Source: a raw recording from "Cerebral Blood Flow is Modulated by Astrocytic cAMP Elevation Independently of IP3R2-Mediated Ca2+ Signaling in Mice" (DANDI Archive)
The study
Astrocytes wrap the brain's blood vessels. The authors ask whether raising astrocyte cAMP changes vessel diameter, and whether that needs calcium release through IP3R2. cAMP is raised with bPAC, a bacterial enzyme that makes cAMP under blue light, expressed in mouse cortical astrocytes by AAV. IP3R2 knockouts, startle and whisker stimulation serve as comparisons.

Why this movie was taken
It is one of many recordings and was not chosen for what it shows. It comes from the control group for the bPAC mice: an awake female C57BL/6j, about 10 weeks old, given a 1 s blue-light pulse. Somatosensory cortex is seen from above by one-photon macroscope. A red astrocytic calcium indicator brightens as calcium rises; vessels are dark and single cells are not resolved. Left: fluorescence, fixed contrast. Right: smoothed change from the first 14 s (mid-grey none, white brighter, black dimmer; -20% to +20%). Blood volume, movement and bleaching also alter brightness; neither motion nor bleaching was corrected. The clip runs 0 to 89.4 s in 150 frames, 0.6 s apart, each averaging 3 raw frames; it is an excerpt of a longer recording. Blue light: 14.2 to 15.2 s; the even flash then is light leaking into the camera. Scale not recorded; orientation may be rotated or mirrored.

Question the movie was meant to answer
In a control mouse, does the astrocyte calcium signal or the appearance of the vessels change after the blue-light pulse, and if so when and where?

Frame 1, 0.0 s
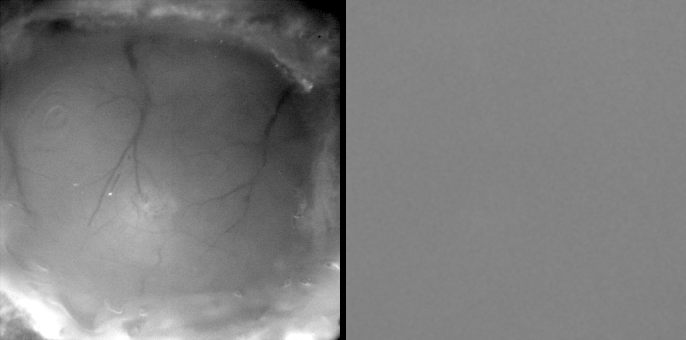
The astrocytes of this awake mouse's somatosensory cortex are near their resting calcium level, with no regional surge under way. Their pooled indicator fluorescence makes the diffuse glow between the vessels, and the change map is almost uniformly mid-grey. That baseline includes this moment, so the match shows steadiness, not an absolute calcium concentration.

Branching surface vessels cross the cortex as dark trunks that taper into finer branches, because blood carries no indicator and haemoglobin absorbs light. Arteries and veins cannot be told apart with confidence here. The uneven glow probably reflects differences in indicator expression, illumination and overlying tissue as much as in calcium.

Astrocyte endfeet ensheathe these vessels where they dive into the cortex. In other work, noradrenaline released during arousal acts on astrocyte receptors, and IP3 then opens IP3R2 on the endoplasmic reticulum, raising calcium across wide areas within seconds. Arterioles set their own diameter through smooth muscle, which neurons, astrocytes and arousal all influence.

In bPAC mice, blue light would drive astrocytic cAMP directly. This control presumably lacks the working enzyme, so the coming pulse tests what light alone does, including startling an animal that may see it. Spontaneous arousal could also produce a response.

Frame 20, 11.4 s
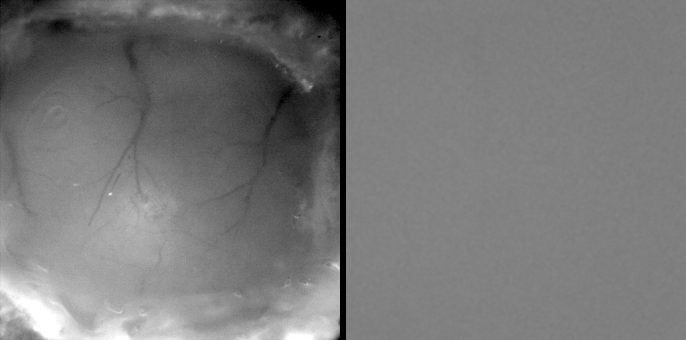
The astrocyte network stays at rest through these 11 s before the pulse: pooled calcium neither surges nor spreads as a wave, and the change map holds near mid-grey over the whole cortex, with only faint frame-to-frame flicker. The vessels keep the same course and show no obvious change in width, though small diameter fluctuations could pass unseen at this magnification.

This quiet suggests that no strong arousal event reached this cortex, since in other work noradrenaline release in awake mice raises astrocyte calcium over wide areas. Single astrocytes and their fine processes may still be flickering, as they commonly do, because such local, unsynchronised signals would average out here. Bleaching has not produced a visible decline either, so a later widespread change of several percent, outlasting the light leak, would stand out against this baseline.

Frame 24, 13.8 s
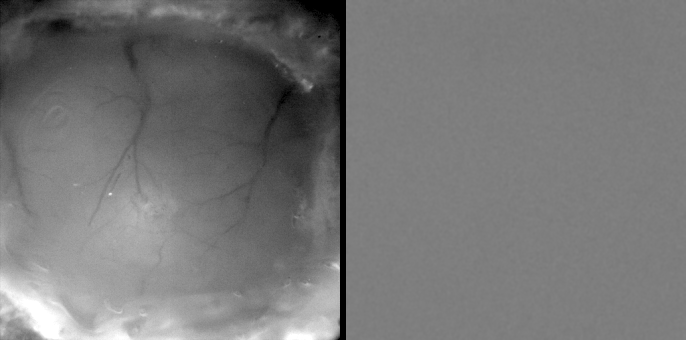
The astrocytes are still at rest in this last view before the blue light, due 0.4 s from now. Their pooled calcium signal shows no rise or travelling wave over these 2.4 s, and the change map stays close to mid-grey across the cortex. Any overall shift is a fraction of the map's range, too small and too even to assign to calcium, blood volume or bleaching. The surface vessels keep their course and apparent width, so no large dilation or constriction is under way.

The pulse will therefore reach a cortex that is not already in a widespread astrocyte calcium response. That makes a carry-over from earlier arousal less likely to explain a later change, although a spontaneous arousal that happened to follow the light could still mimic a response to it.

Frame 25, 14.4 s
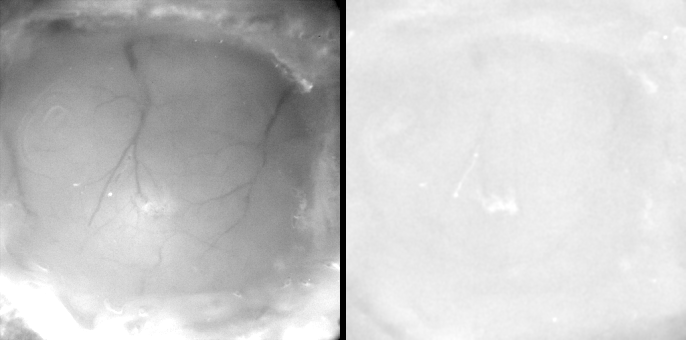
The astrocytes' calcium state cannot be read at this moment: the blue pulse has begun, and light leaking into the camera lifts nearly the whole field at once, close to the top of the map's range. The brightening covers the tissue around the cortex as well as the cortex itself, with no origin or advancing front. A calcium response would need time to build through receptor activation and IP3-driven release, typically a second or more after arousal in other work.

The strongest spots, a thin streak beside the central vessel and a patch near its lower branches, are probably material that scatters blue light or fluoresces under it, not groups of responding astrocytes. The vessels keep their course and apparent width; arteriolar smooth muscle would in any case barely have begun to respond. If the animal sees the flash, arousal could be starting now, but only a change that outlasts the pulse could show it.

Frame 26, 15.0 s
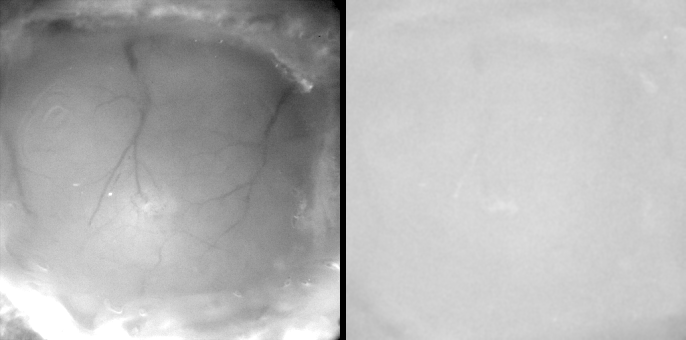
The astrocytes' calcium state is still hidden by the blue light, and nothing here looks like a cellular response. The excess brightness has dropped from near the top of the map's range to roughly two thirds of it, falling together over the cortex and the surrounding tissue. Astrocytes recovering from a calcium rise would not be expected to decline so evenly, or to involve the area outside the cortex. More likely, this averaged frame spans the end of the pulse at 15.2 s and mixes lit with unlit raw frames.

The streak beside the central vessel and the patch near its lower branches fade along with the leak, which supports scatter or blue-excited fluorescence over local astrocyte activity. A calcium rise of a few percent could still lie beneath it. The vessels keep their apparent width, so no large dilation or constriction has begun within about a second of light onset.

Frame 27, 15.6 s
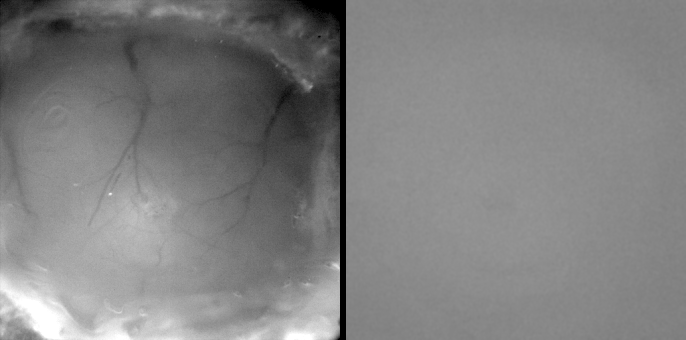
The astrocytes become readable again within 0.4 s of the light going off, and they show no large, widespread calcium rise. The change map falls from roughly two thirds of its range to close to mid-grey across cortex and surroundings together, which confirms that most of the brightening was light leak.

The cortex still sits about 2 to 2.5% above baseline, while the surrounding margins are mostly less than 1% above. This could be the first part of an arousal-driven calcium rise, but some red indicators based on mApple also brighten briefly after blue light with no change in calcium (PMC4846379). The next seconds should help: photoswitching would only decay, whereas IP3-driven release would keep building.

The patch near the central vessel's lower branches is now about 0.3% darker than its surroundings. The tissue has not measurably moved, so the patch probably carries little indicator and misses the brightening around it. The vessels keep their apparent width, so arteriolar muscle has not visibly responded.

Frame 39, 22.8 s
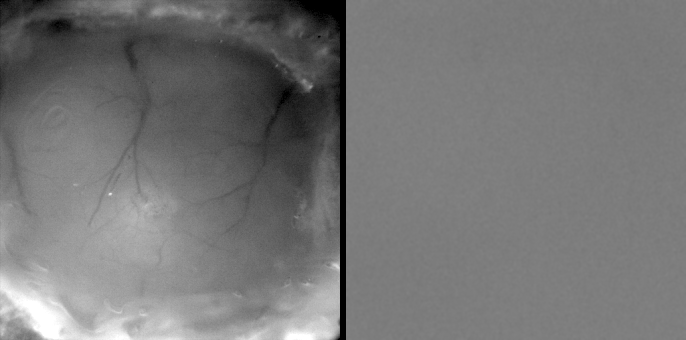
The astrocytes mount no sustained, widespread calcium response in the 7.6 s after the light, but a small, brief excess does follow it. It edges up from about 2% at 15.6 s to about 2.5% at 16.2 s, with up to 3% beside the central vessel, is still near 2% at 16.8 s, drops to about 1% at 17.4 s and is close to baseline from 19.2 s.

Photoswitching may contribute, but alone it fits poorly. A related mApple-based sensor relaxes after blue light with a time constant near half a second (PMC11095934), whereas this excess holds its level for 1.6 s after the pulse. The indicator here is not identified, so slower switching cannot be excluded. A small calcium response to seeing the flash is possible. So is a change in blood absorption: in other mice, fluorescence from calcium-insensitive GFP changes by about 1% with locomotion (PMC12119086).

The darker patch near the central vessel's lower branches fades along with the excess, as indicator-poor material should. The surface vessels keep their course and apparent width. If the flash startled the mouse, the astrocytes responded at most weakly and the vessels not visibly.

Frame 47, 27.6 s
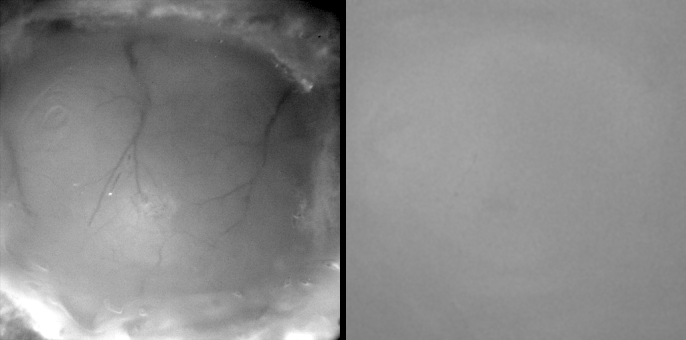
The astrocytes now appear to begin a widespread calcium rise, about 12 s after the light went off. Their pooled signal stays within about half a percent of baseline through 24.6 s, edges up from about 25.2 s, gains one or two percent by 27.0 s and reaches about 3 to 4% at 27.6 s. The cortex climbs almost everywhere together, without a travelling front, but the region beside the central vessel already leads at about 5%.

The patch near the central vessel's lower branches lags its surroundings again. A brighter lamp should lift it equally, so the signal probably comes from the indicator, long after the small excess that followed the light had gone. At 27.6 s the central trunk gains about half a percent more than its neighbours, and one cortical margin also brightens. Slight constriction or a small movement could do this, and less haemoglobin absorption may add to the rise, but no vessel clearly narrows.

This accelerating, near-synchronous rise fits noradrenaline reaching many astrocytes at once and triggering IP3R2-dependent release, as described elsewhere. The long delay makes spontaneous arousal or movement more likely than a direct response to the flash, but behaviour is not visible and one trial cannot separate them.

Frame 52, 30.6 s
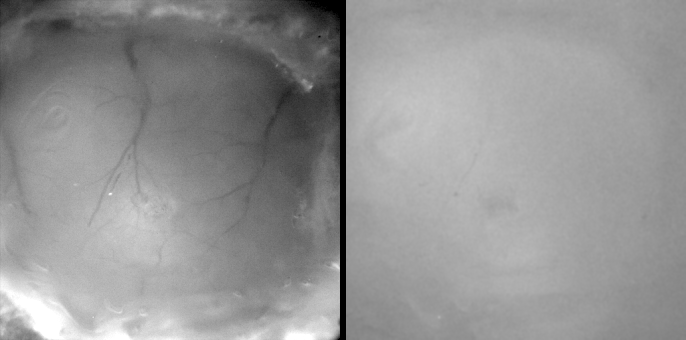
The astrocytes' calcium rise is real and still building. Their pooled signal goes from about 4% to roughly 6 to 9% above baseline over most of the cortex, with a brief stall around 29.4 s before it climbs again. All regions rise together, but most strongly in the cortex to one side of the central vessel. That unevenness could reflect more noradrenaline input or receptor-driven release there, or simply more indicator against background.

The patch near the vessel's lower branches, a ring-like feature in the brightest region, and the streak and bright spot beside one branch all lag. The streak and patch also stood out under the blue light, so they are probably indicator-poor material whose steady fluorescence dilutes the change. Dilation could darken a vessel edge too, but would be expected along more of the tree, and the vessels show no clear width change.

A multi-second build fits IP3-driven release after arousal, though lower blood absorption or movement may contribute. The surroundings brighten slightly as well, possibly through scattered cortical light.

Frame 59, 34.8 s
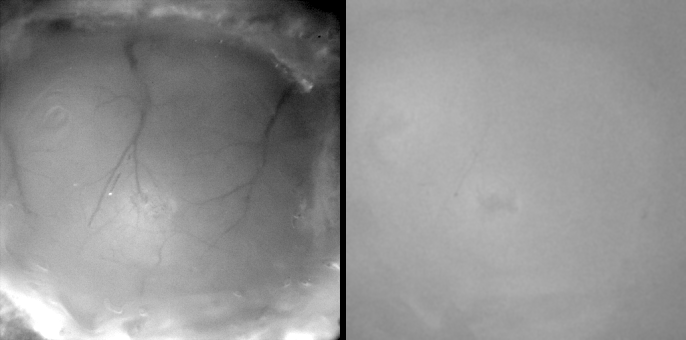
The astrocytes' calcium response crests and starts to reverse. Their pooled signal climbs to roughly 11 to 12% above baseline beside the central vessel and 7 to 8% over most of the remaining cortex, and holds there from about 31.2 to 33.6 s. It then drops to about 8% and 5.5% respectively by 34.8 s, falling everywhere together and in proportion to how far each region had risen.

A rise over about 7 s with a short plateau fits receptor-driven IP3 release. The decline would follow as release slows and pumps return calcium to the endoplasmic reticulum or out of the cell. The last drop is quick for a large astrocyte population, so increased blood absorption or movement may contribute.

The central trunk briefly brightens more than its surroundings at 31.2 s, as does the nearby cortical margin, and its apparent width dips by about 10% in that one frame. A short constriction early in the crest is possible, though movement could also produce it. By 34.8 s the opposite appears: a faint dark line runs farther along one branch. Sideways displacement stays below a tenth of a pixel, so slight dilation or extra blood is the better reading, though the branch shows no clear widening. The crest comes 16 to 18 s after the light, so spontaneous arousal remains the likelier trigger.

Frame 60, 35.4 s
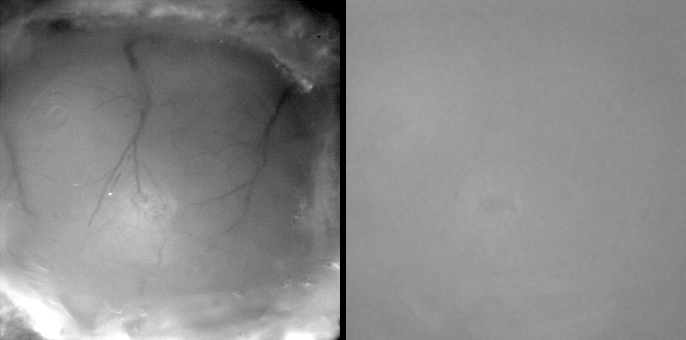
The astrocytes' calcium response keeps collapsing. Their pooled signal falls by a further two percentage points or so in 0.6 s, to roughly 3 to 5% above baseline. The cortex dims together, with no retreating front; the region beside the central vessel still leads, at about 4.7% against 3.3% across the vessel, so every region is losing signal in proportion. Pumps clearing calcium as IP3-driven release wanes could produce this, but more than half of a rise that took about 7 s has gone in under 2 s. Astrocyte transients usually decay more slowly in other work, so increased blood absorption or an end to movement probably speeds the fall.

The patch near the vessel's lower branches, the bright spot and the ring-like feature lose contrast as the tissue signal drops, as indicator-poor material should. The dark line along the branch behaves differently: it persists, and now extends up toward the trunk. Extra blood or slight dilation in this vessel would do this without any measurable widening, and would fit blood absorption helping to pull the signal down.

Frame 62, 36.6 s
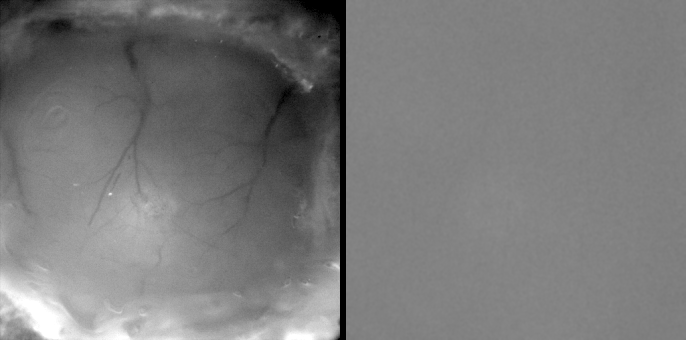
The astrocytes' pooled calcium signal is almost back to its pre-pulse level, ending the widespread event about 11 s after it began. The excess falls from roughly 3 to 5% at 35.4 s to about 2% at 36.0 s, and to within about half a percent of baseline over most of the cortex at 36.6 s. The cortex settles together, and the region that had risen most no longer stands out. The fall slows as it nears baseline, as expected when pumps clear the remaining calcium after release has stopped.

Nearly the whole rise has nonetheless gone in about 3 s, so added blood absorption may still be hiding some residual calcium. If so, the signal could next dip below baseline or rebound. The dark line along the central vessel's branch supports this: it is strongest at 36.0 s and still faintly present at 36.6 s, when the tissue signal that might have set it off has nearly vanished. More blood in the branch would explain it, but the vessels keep their apparent width, so no clear dilation can be claimed. The indicator-poor patch now blends in, perhaps with a faint excess around it.

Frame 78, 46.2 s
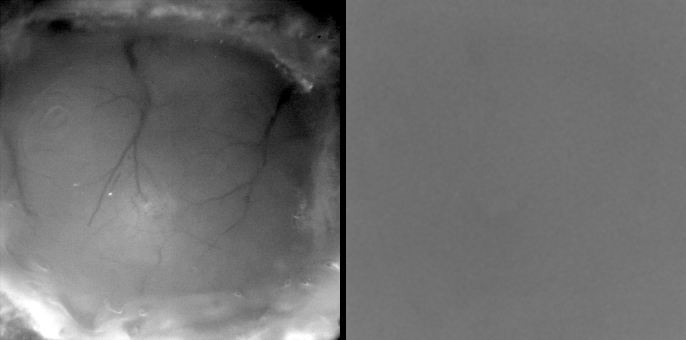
The astrocytes' pooled signal does not settle at its pre-pulse level: it undershoots by about 1% by 38.4 s, then sinks slowly to roughly 2 to 3% below baseline by 46.2 s, deepest beside the central vessel, where it had risen most. No second rise or wave appears.

This is the dip I suggested extra blood might cause. More haemoglobin after arousal would absorb more light, and astrocytic calcium could also fall below rest as pumps outlast release. Bleaching may add to the slow decline, but the signal lost only about half a percent in the first 25 s, so steady bleaching alone fits poorly with a drop that follows the event.

The dark line along the branch fades by about 39 s, so any extra blood there outlasts the calcium event by only a few seconds. The indicator-poor patch now looks slightly brighter than its surroundings, so it dims less. A calcium fall or bleaching would do this, as would blood absorption if the patch lies above the cortex. The central vessel's trunk is faintly darker at 46.2 s but not clearly wider. The tissue has not measurably shifted, so slight dilation or extra blood is more likely than movement.

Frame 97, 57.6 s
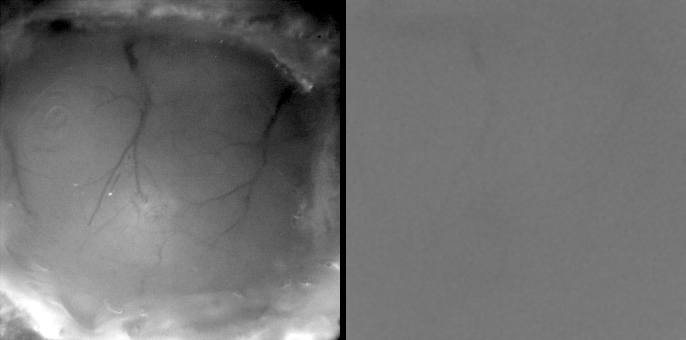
The astrocytes show no second calcium surge. Their pooled signal wavers between about 0.5 and 2.5% below baseline, recovering by 48.0 s, dipping at 49.8 s, rising again by 55.2 s and easing back at 57.6 s. Bleaching cannot reverse in this way, so the low point at 46.2 s was at least partly a reversible fluctuation, not just the slow sinking I described. Most of the tissue outside the cortex changes much less than the cortex does, so lamp drift is unlikely to be the main cause. Changing blood volume, small calcium fluctuations or movement could all contribute.

The central vessel's trunk and main branch darken faintly relative to the tissue at 49.8 s, again around 54 s and from 55.8 to 57.6 s, and the second vessel tree shows a weaker trace each time. The darkening is symmetrical across the trunk and the tissue is not displaced, so slight dilation or more blood in these vessels is more likely than a sideways shift. Any widening is only a few percent, close to the limit of detection, and this comes more than 30 s after the light, so it is weak evidence for any response to it.

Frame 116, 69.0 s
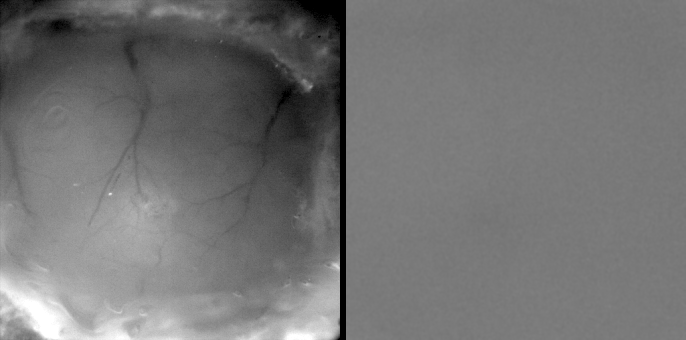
The astrocytes stay quiet through most of this interval, with no second calcium surge, and their pooled signal remains about 1 to 2% below its pre-pulse level. At 69.0 s it has edged up by about half a percent, slightly more in the cortex beside the central vessel that led the earlier rise. A small calcium rise may be beginning, but the step is no larger than recent wavering and needs to keep climbing to count. The zone around the central vessel's lower branches stays slightly dimmer than the rest, as it has for many seconds, and the indicator-poor patch within it hardly differs from its immediate surroundings, so it does not yet help to identify calcium.

The darkening along the central vessel's trunk weakens by about a third soon after 57.6 s, then holds until just before the end, when it is almost gone at 69.0 s; the second tree's trace fades early. With no displacement of the tissue to explain it, slight dilation or extra blood relaxing back is the likeliest reading. No vessel visibly changes width, so nothing here points to a lasting vascular effect of the light.

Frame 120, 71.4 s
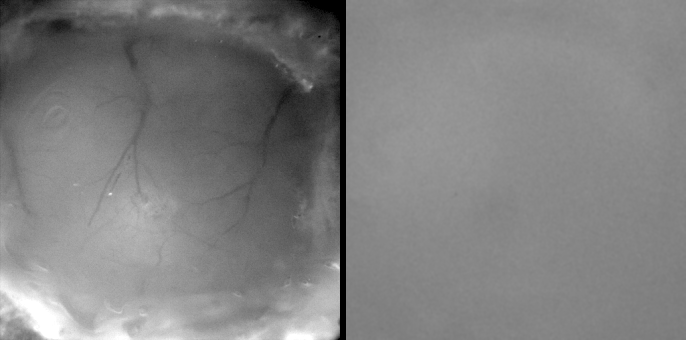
The astrocytes are now starting a second widespread calcium rise, about 55 s after the light. The small step suspected at 69.0 s holds through 69.6 s and then keeps climbing: their pooled signal reaches about baseline by 70.2 s, roughly 1% above it by 70.8 s and 2 to 3% by 71.4 s. As in the first event, the cortex brightens together without a travelling front, most strongly beside the central vessel, while the indicator-poor patch and the bright spot beside one branch lag.

The repeated pattern and accelerating start fit another burst of noradrenaline driving IP3-dependent release in many astrocytes, though lower blood absorption or movement could still contribute. No blue pulse came just before this rise, so the cortex can apparently produce such events without one. This strengthens the case that the first was spontaneous too, without proving it.

From 70.8 s the central trunk, the second vessel tree and one cortical margin brighten by a few tenths of a percent more than their surroundings, as the trunk and margin did at the first onset. Less blood in these vessels at arousal could do this, or a small movement, and no vessel clearly changes width.

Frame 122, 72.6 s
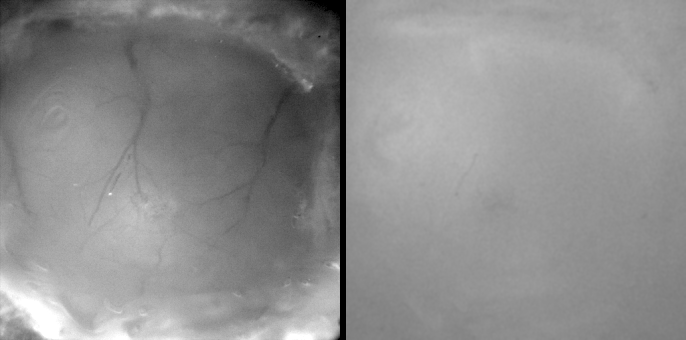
The astrocytes' second calcium rise is accelerating. Their pooled signal goes from 2 to 3% above baseline to roughly 3 to 5% at 72.0 s and 5 to 8% at 72.6 s, covering in about 1 s what took the first event two to three. The cortex brightens together, again most strongly beside the central vessel, while the streak, ring-like feature and indicator-poor patch lag as before. This repetition fits noradrenaline recruiting the same astrocytes, with IP3-dependent release amplifying itself as calcium promotes further opening of IP3R2.

The upper trunk of the central vessel, the second vessel tree and a band along the nearby cortical margin now brighten by up to about 1% more than their surroundings. The trunk loses about a tenth of its contrast and 7 to 10% of its apparent width, somewhat more than measurement noise. Arousal-related constriction, with less blood absorbing light, could do this in both trees at once. Sideways movement is less than a tenth of a pixel, but a change of depth or focus would not show that way, and the matching band at the margin keeps it possible. Movement may therefore be adding to the steep rise, though it would not readily lift the whole cortex.

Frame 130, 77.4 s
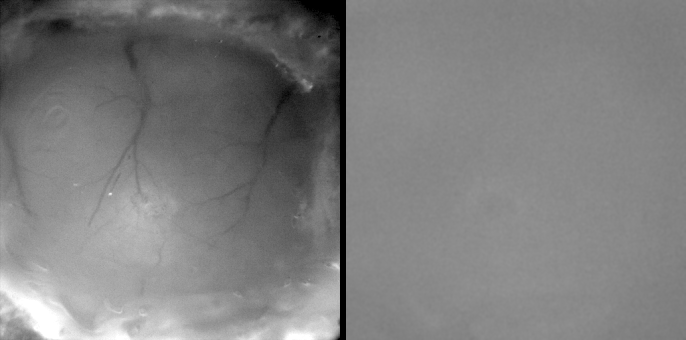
The astrocytes' second calcium event peaks and ends within this interval, about 8 s after it began. Their pooled signal peaks at roughly 10% above baseline beside the central vessel between 73.2 and 74.4 s. Cortex across that vessel peaks at about the same time but lower, near 6 to 8%, and cortex toward the lower branches runs only about half a second behind, so the astrocytes respond almost together with no clear front. The signal eases through 75.6 s, then falls fast to roughly 3% at 76.8 s and one or two percent at 77.4 s.

Pumps would clear calcium as IP3-driven release wanes, but this fall is again quick for astrocytes, so returning blood absorption or the end of movement probably steepens it. The main branch of the central vessel darkens slightly from about 76.2 s, just as it did while the first event fell, which fits extra blood or slight dilation as calcium recovers. The indicator-poor patch loses contrast as before, leaving a faint excess around it.

The brightening of the central trunk and cortical margin is strongest around 72.6 to 73.2 s, about halved by 74.4 s and gone by 76 s, so it reverses before the tissue signal does. It is therefore separable from the calcium rise: a brief movement or a short arousal-related constriction fits. After that peak, no vessel clearly changes width.

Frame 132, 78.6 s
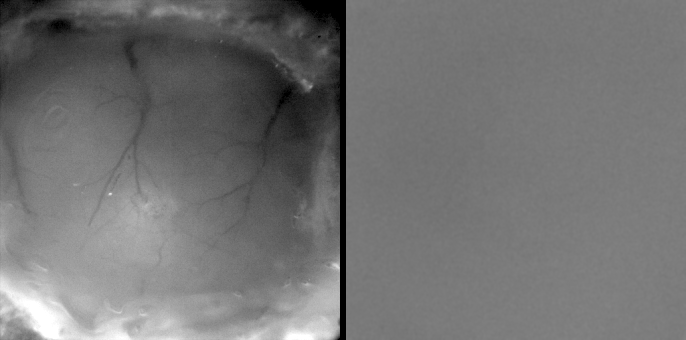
The astrocytes' second calcium event is over. Their pooled signal falls from one or two percent above the pre-pulse level at 77.4 s to about that level at 78.0 s, then roughly 1 to 2% below it at 78.6 s. The cortex was already that far below just before this event began, so the signal has so far returned to its own starting point rather than undershot it.

The cortex beside the central vessel, which led both rises, is now marginally the dimmest. Pumps drawing calcium down most where most was released could produce this, but so could greater blood volume there. The fall also includes the tissue around the cortex and barely slows as it passes the pre-pulse level, so something other than calcium clearance, such as blood absorption, movement or lamp drift, probably contributes. The indicator-poor patch blends into its surroundings, and no vessel visibly changes width.

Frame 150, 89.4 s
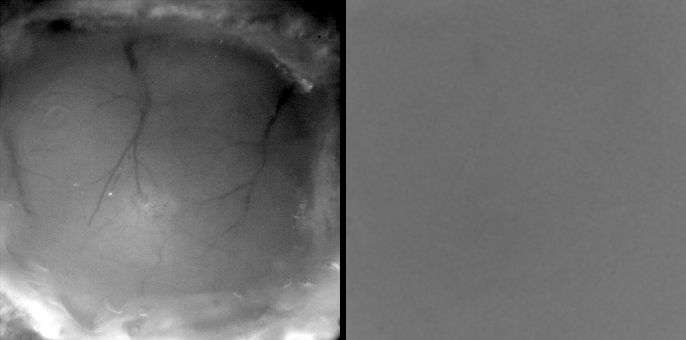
The astrocytes' second event is also followed by an undershoot. Their pooled signal falls from 1 to 2% below the pre-pulse level at 78.6 s to about 2% below by 80.4 s and nearly 3% below at 84 to 86 s, deepest beside the central vessel that had led the rise. It partly recovers at 87.6 s before dipping again by 89.4 s. This goes below the event's starting level, so the simple return I described at 78.6 s was incomplete. Added blood absorption or calcium pumped below rest could explain it; bleaching may lower the floor but cannot produce the recovery. The indicator-poor patch again dims less than the cortex around it.

The central vessel's trunk is faintly darker at 89.4 s, as it was after the first event. Slight dilation or extra blood is possible; the tissue has not measurably shifted, but no widening is clear.

Overall, this control shows no sustained calcium response promptly after the light. Its two widespread events, beginning about 10 and 54 s after the pulse, look more like spontaneous arousal or movement, though one trial cannot exclude a delayed effect on the first.

